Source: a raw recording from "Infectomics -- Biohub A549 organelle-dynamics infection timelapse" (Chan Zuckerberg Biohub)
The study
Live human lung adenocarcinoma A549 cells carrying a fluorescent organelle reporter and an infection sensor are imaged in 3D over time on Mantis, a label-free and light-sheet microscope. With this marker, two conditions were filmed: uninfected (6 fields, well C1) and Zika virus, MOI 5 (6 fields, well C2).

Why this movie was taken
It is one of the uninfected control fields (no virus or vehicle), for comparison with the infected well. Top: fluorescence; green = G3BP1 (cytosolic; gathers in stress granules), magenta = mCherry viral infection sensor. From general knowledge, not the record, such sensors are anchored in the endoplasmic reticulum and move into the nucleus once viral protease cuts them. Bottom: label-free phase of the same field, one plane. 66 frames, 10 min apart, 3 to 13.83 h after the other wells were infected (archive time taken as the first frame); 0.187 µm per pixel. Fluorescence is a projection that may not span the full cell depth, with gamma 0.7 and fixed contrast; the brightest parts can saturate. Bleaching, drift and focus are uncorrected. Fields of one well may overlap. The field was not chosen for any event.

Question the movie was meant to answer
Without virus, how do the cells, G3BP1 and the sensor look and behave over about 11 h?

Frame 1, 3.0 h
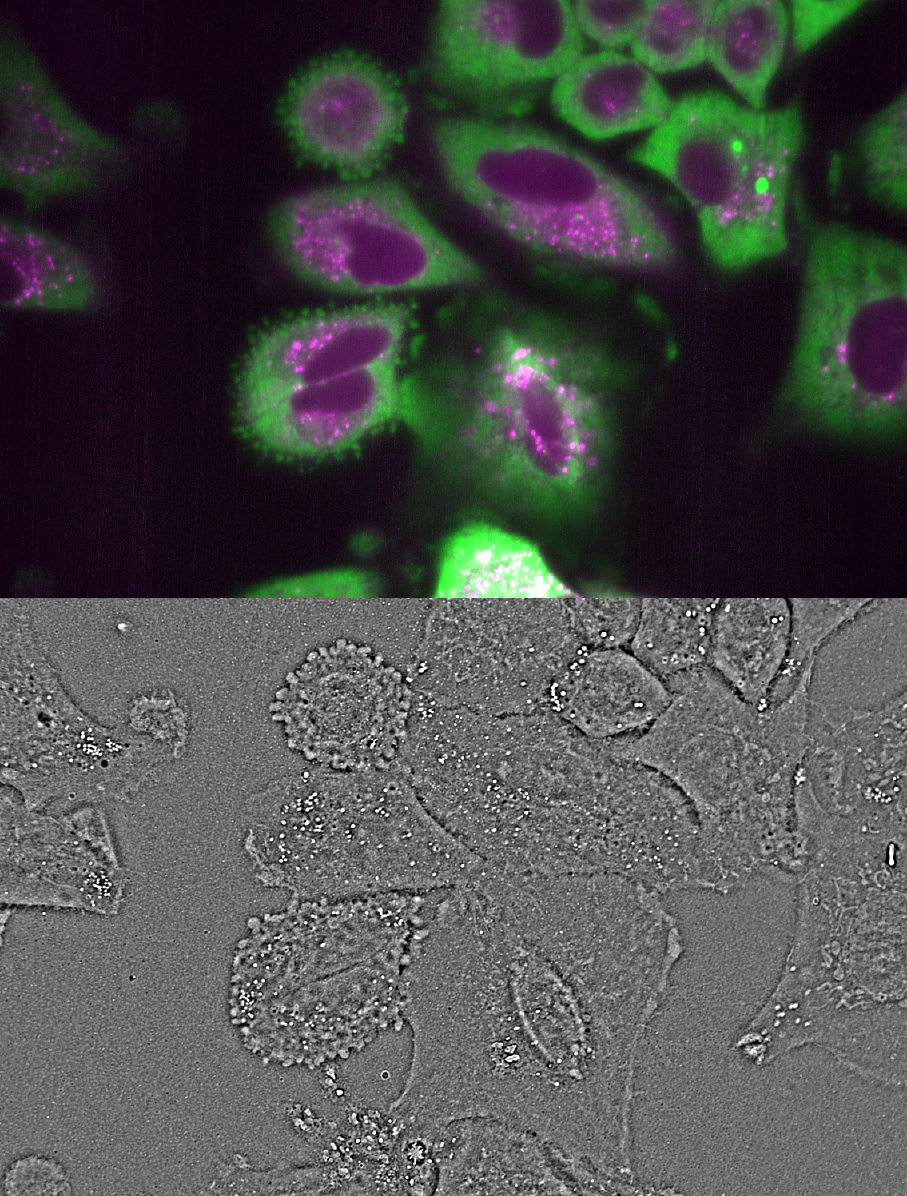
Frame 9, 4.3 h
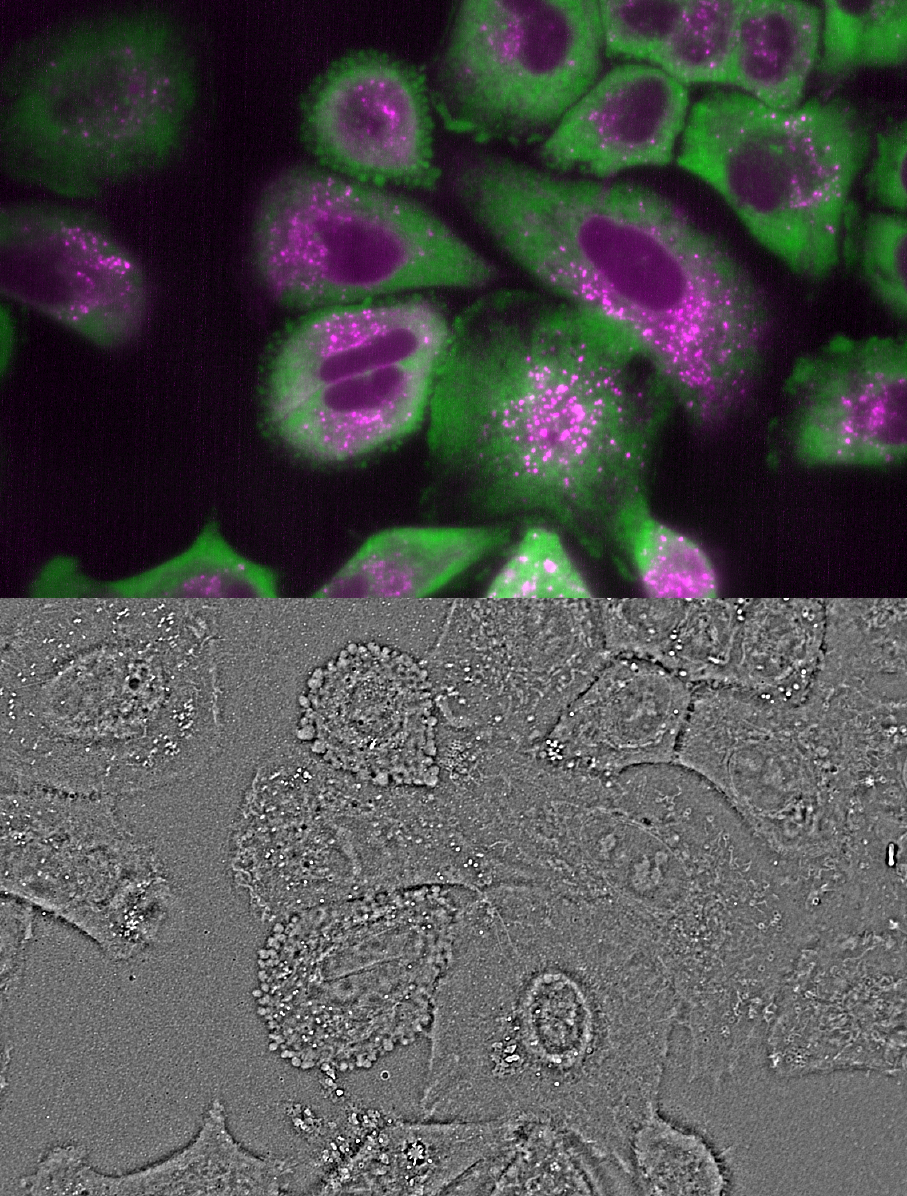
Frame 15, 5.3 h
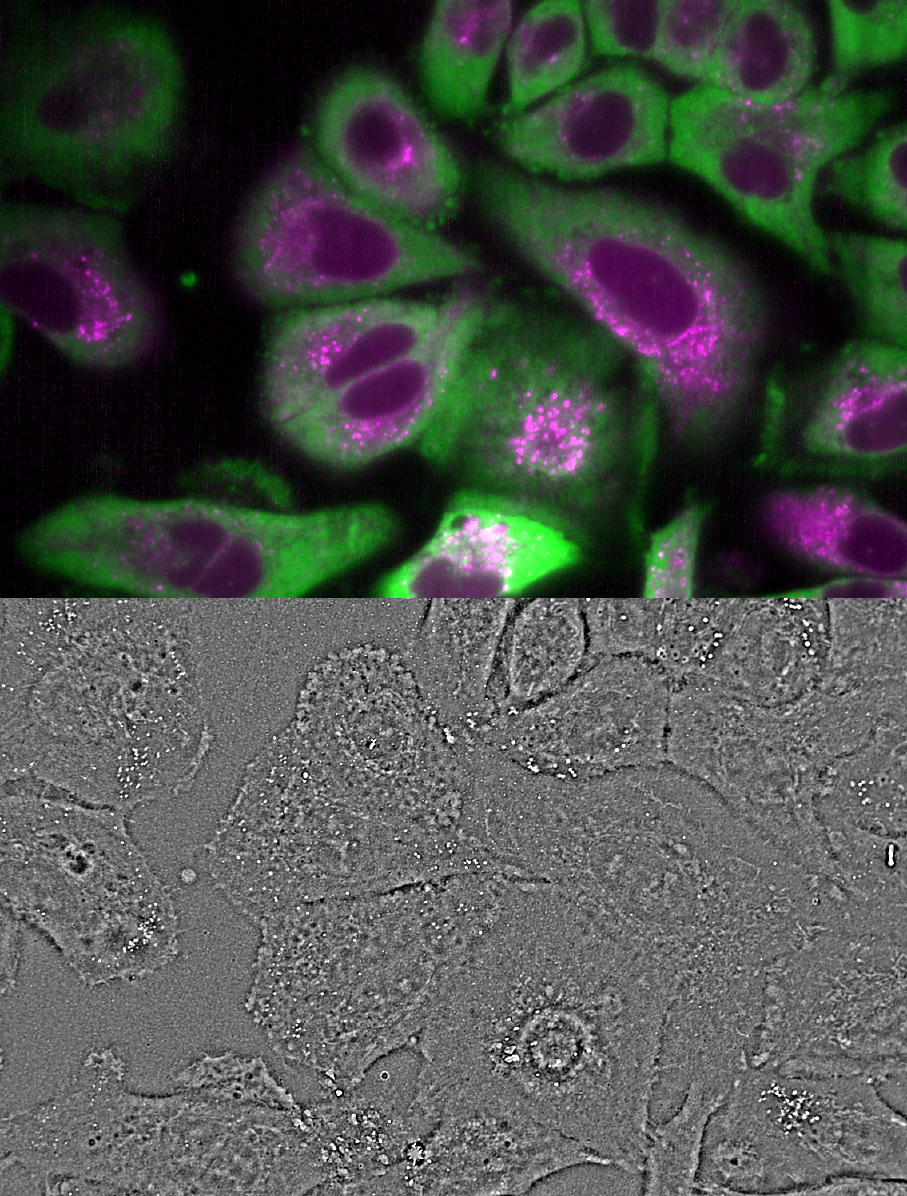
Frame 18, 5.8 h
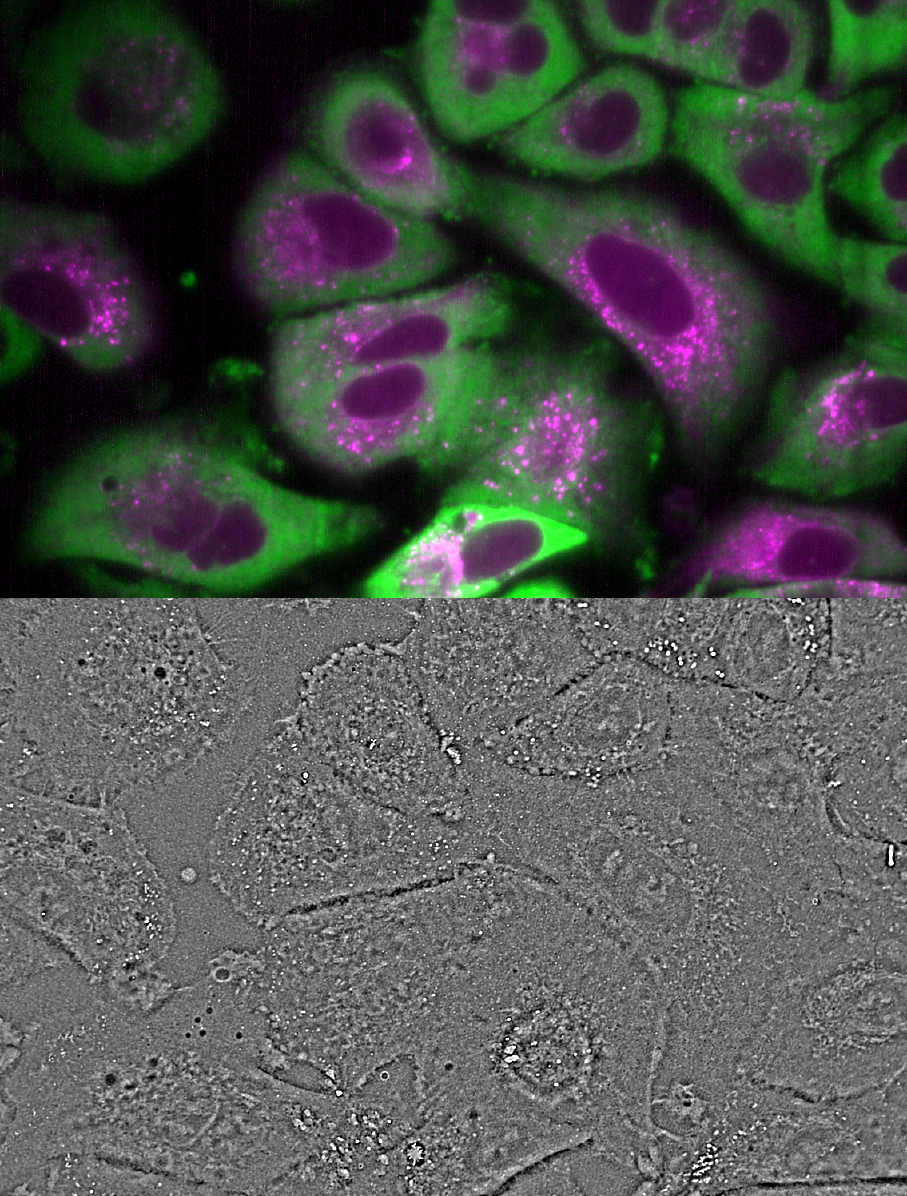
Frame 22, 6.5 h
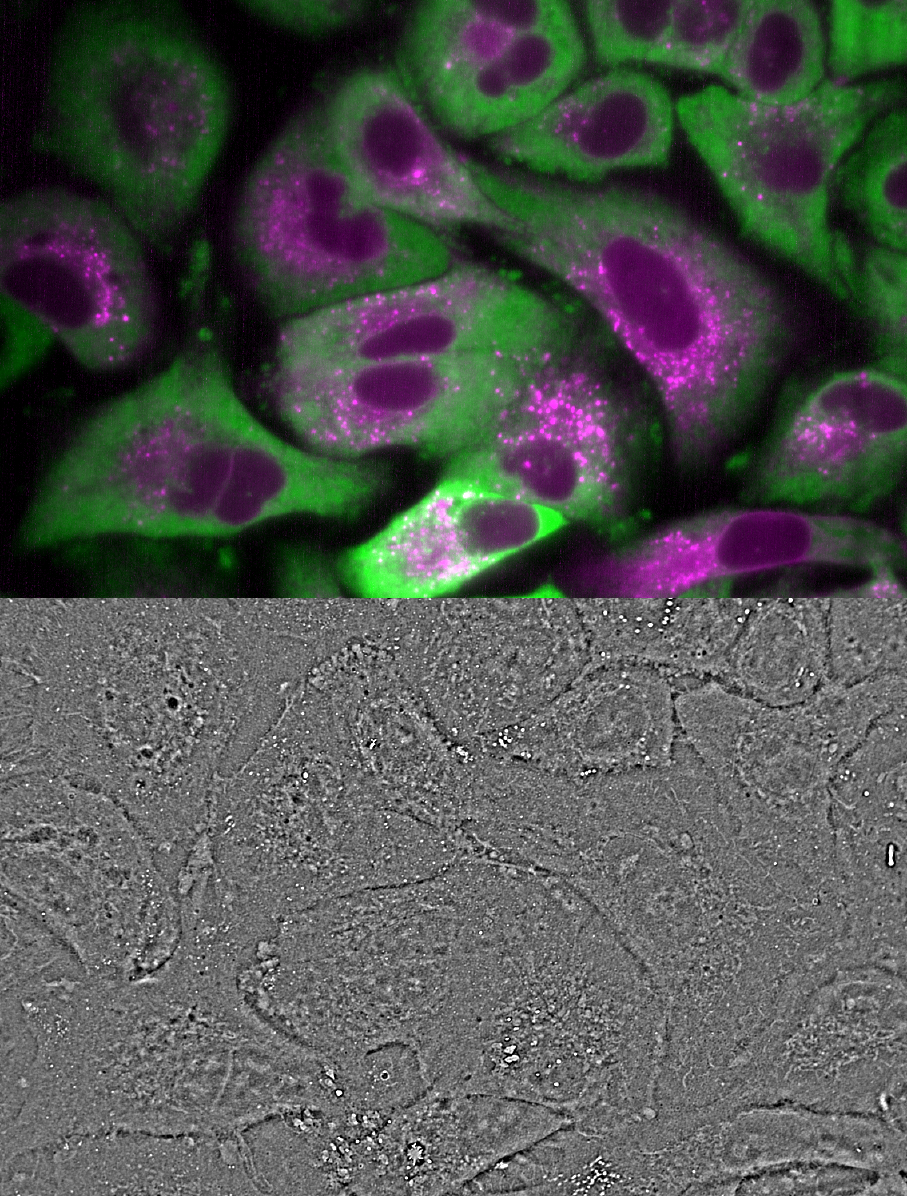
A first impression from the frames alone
All three cells that bleb at the start divide within about 1.5 h of each other, 6-7.5 h later. Seen: the single blebbing cell becomes the upper neighbour that divides at about 9.2 h, and the two cells of the blebbing pair divide at about 10.3 and 10.5 h. All three were already in interphase at 3.0 h and kept blebs for more than an hour. Known: post-mitotic blebbing usually lasts minutes, and A549 cycles take roughly a day. Inference: the notes' reading of the pair as just-born sisters is therefore doubtful, because it would imply a cycle near 7 h. The blebs more likely mark slow re-adhesion, recovery from handling, or a contractile state late in the cycle. The pair may still be sisters from an earlier division, since they divide nearly together. A link between prolonged blebbing and an approaching division is not explained by the background.

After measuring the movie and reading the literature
Blebbing cells later divide, like their neighbours
Three of three lung cancer cells whose surfaces bubble at the start of the film divide about six to seven and a half hours later, but eight of ten other cells followed in the same field also divide, and none of five bubbling cells in other fields of the well was seen to divide at that interval, so these few cells give no sign that bubbling foretells division.

The tests that would settle the question are missing: smooth cells in the other fields were not scored, scoring was by eye, and there is no cycle reporter. What follows shows only that a link lacks support.

In this uninfected field one rounded cell and an adjoining pair carry small blebs around their edges when filming starts. The first reader saw that all three later divide close together, and asked whether long-lasting blebbing announces division.

The description is right, 3 of 3. Blebs are present in the fluorescence projection and the separate phase plane, so projection did not make them; they fade at frames 9-13 as the cells flatten. The single cell was tracked through frames 11-36 and is two daughters at 9.2 h. The pair, followed by eye, split at 10.3 and 10.5 h. These blebs do not mark dying cells. Birth just before filming would imply a cycle of about 7.5 h, so the reader's doubt stands.

The suggested link is not supported. Eight of ten other followable cells in the field also divide, at frames from about 15 to 63, and the smooth cell between the blebbers does so at frame 42. Two numbers lean the other way: by frame 46 only four of those ten had divided (chance of 3/3: 0.06, or 0.16 if the pair counts once), and 7% of random triples cluster as tightly. Both were computed after the fact, and the pair are probably sisters, whose cycle times are known to correlate (PMC6303304).

Five blebbing cells in other fields of the well repeat the timing 0 of 5 times. In 002001 one divides at frame 22, having blebbed to at least frame 12, and both daughters bleb for hours. In 000001 two weak blebbers wait until about frame 55 and beyond 60. In 001000 two reporter-dark cells were not seen to divide; with sparse phase sampling and blank frames a missed division is possible. Together 5 of 8 early blebbers were seen to divide, 4 of 8 by frame 46.

The 002001 daughters also show that blebbing after division can outlast minutes, so that premise of the reader is too strict.

The best reading is ordinary: a few cells sit for an hour or more in a blebbing state and divide much like the rest. Spontaneous blebbing in a small fraction of untreated cells is published for HT1080 (PMC10778383); only the fates of these few A549 cells are added. The cause is untested, and the record omits seeding and medium-change times. All controls come from one well, so a weak association is not excluded.

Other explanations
R1. Blebbing marks an approaching division or a contractile late-cycle state. For: 3/3 here by f46 versus 4/10 others, and the 002001 cell that divides at f22 soon after blebbing. Against: 2 of 8 blebbers with no division seen in 10.8 h (001000), 2 of 8 that wait about 9 h or more (000001), and 8/10 non-blebbers dividing. The two undivided cells lack reporters, so a missed division is possible. About 15%.

R2. The pair are just-born sisters still blebbing after mitosis. For: a symmetrical touching pair; both daughters in 002001 bleb for at least 2-3 h (f25-42) with re-formed nuclei, so 'post-mitotic blebbing lasts minutes' cannot by itself exclude this. Against: the pair divides 7.3-7.5 h after f1, too short for a cycle. Birth just before filming: about 3%. Sisters from an earlier division: about 65%, inferred from position, appearance and the 10-min gap; ancestry is not seen.

R3. Slow re-adhesion or recovery from plating or medium change (a cause of the blebs, compatible with the best explanation). For: blebs fade while cells flatten, mostly near movie start. Against: blebs appear later in the 002001 daughters; seeding and handling times are not in the record. Untested, about 50%.

R4. Apoptosis. Excluded for these three: 3 of 3 divide. The shrinking blebber in the Zika field may be dying.

R5. Identity swap or imaging artefact. Not seen; blebs appear in fluorescence and phase. Below 5%.

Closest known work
Nearest, PMC10778383 (opened, passages): untreated HT1080 cultures contain 0-5% spontaneously blebbing cells, linked to vimentin lying away from the edge; daughters bleb at the poles as they re-spread during cytokinesis. Same: a minority of interphase cells bleb without treatment, with smooth neighbours. Differs: other cell line, and in the passages read no follow-up to the next division. Left as new: only the tracked fates of 8 early blebbers and 1 lineage in A549, which show no clear pattern.

PMC4807848 (opened, passages): cells that round up or detach store excess surface as bleb-like protrusions. Same: blebs on a rounded, poorly spread cell. Differs: minutes-scale, trypsin detachment and modelling. Its reference list includes Porter 1973 (PMC2109012, surface changes through the CHO cell cycle) and Erickson and Trinkaus 1976 (blebs as reserve membrane in spreading). Porter could not be opened and could already describe cell-cycle-dependent blebs; Erickson was not looked up. Both are leads only.

PMC6303304 (opened, passages): sister cycle times correlate r=0.85, mean difference 2.3 h. Same: explains near-synchronous division of a probable sister pair. Differs: leukaemia cells, no blebbing.

No result linking prolonged interphase blebbing to time of the next mitosis was found in five topical searches, titles and abstracts only.

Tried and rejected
Automatic nuclear tracking of the pair and the smooth middle cell failed (merged or jumping nuclei), so these identities rest on viewing frames. The rim-spot index falls with time in the blebbers but also in the smooth cell, so it is not a clean blebbing score. A pooled statistic over fields was not made: smooth cells elsewhere were not scored, fields may overlap, and blebbers are few. A colour match to test clonality was begun and not completed. The right-hand cell with ragged protrusions at f4-16 (no division to f66) was called ruffled, not blebbing, because they are one-sided and irregular; it is one of the 10 comparison cells. Scoring it as a blebber would give 3/4 blebbers and 8/9 others, which weakens the link further. A bright green cell whose fate is unclear at f65-66 was counted as undivided. Edge cells and cells that could not be followed were left out.

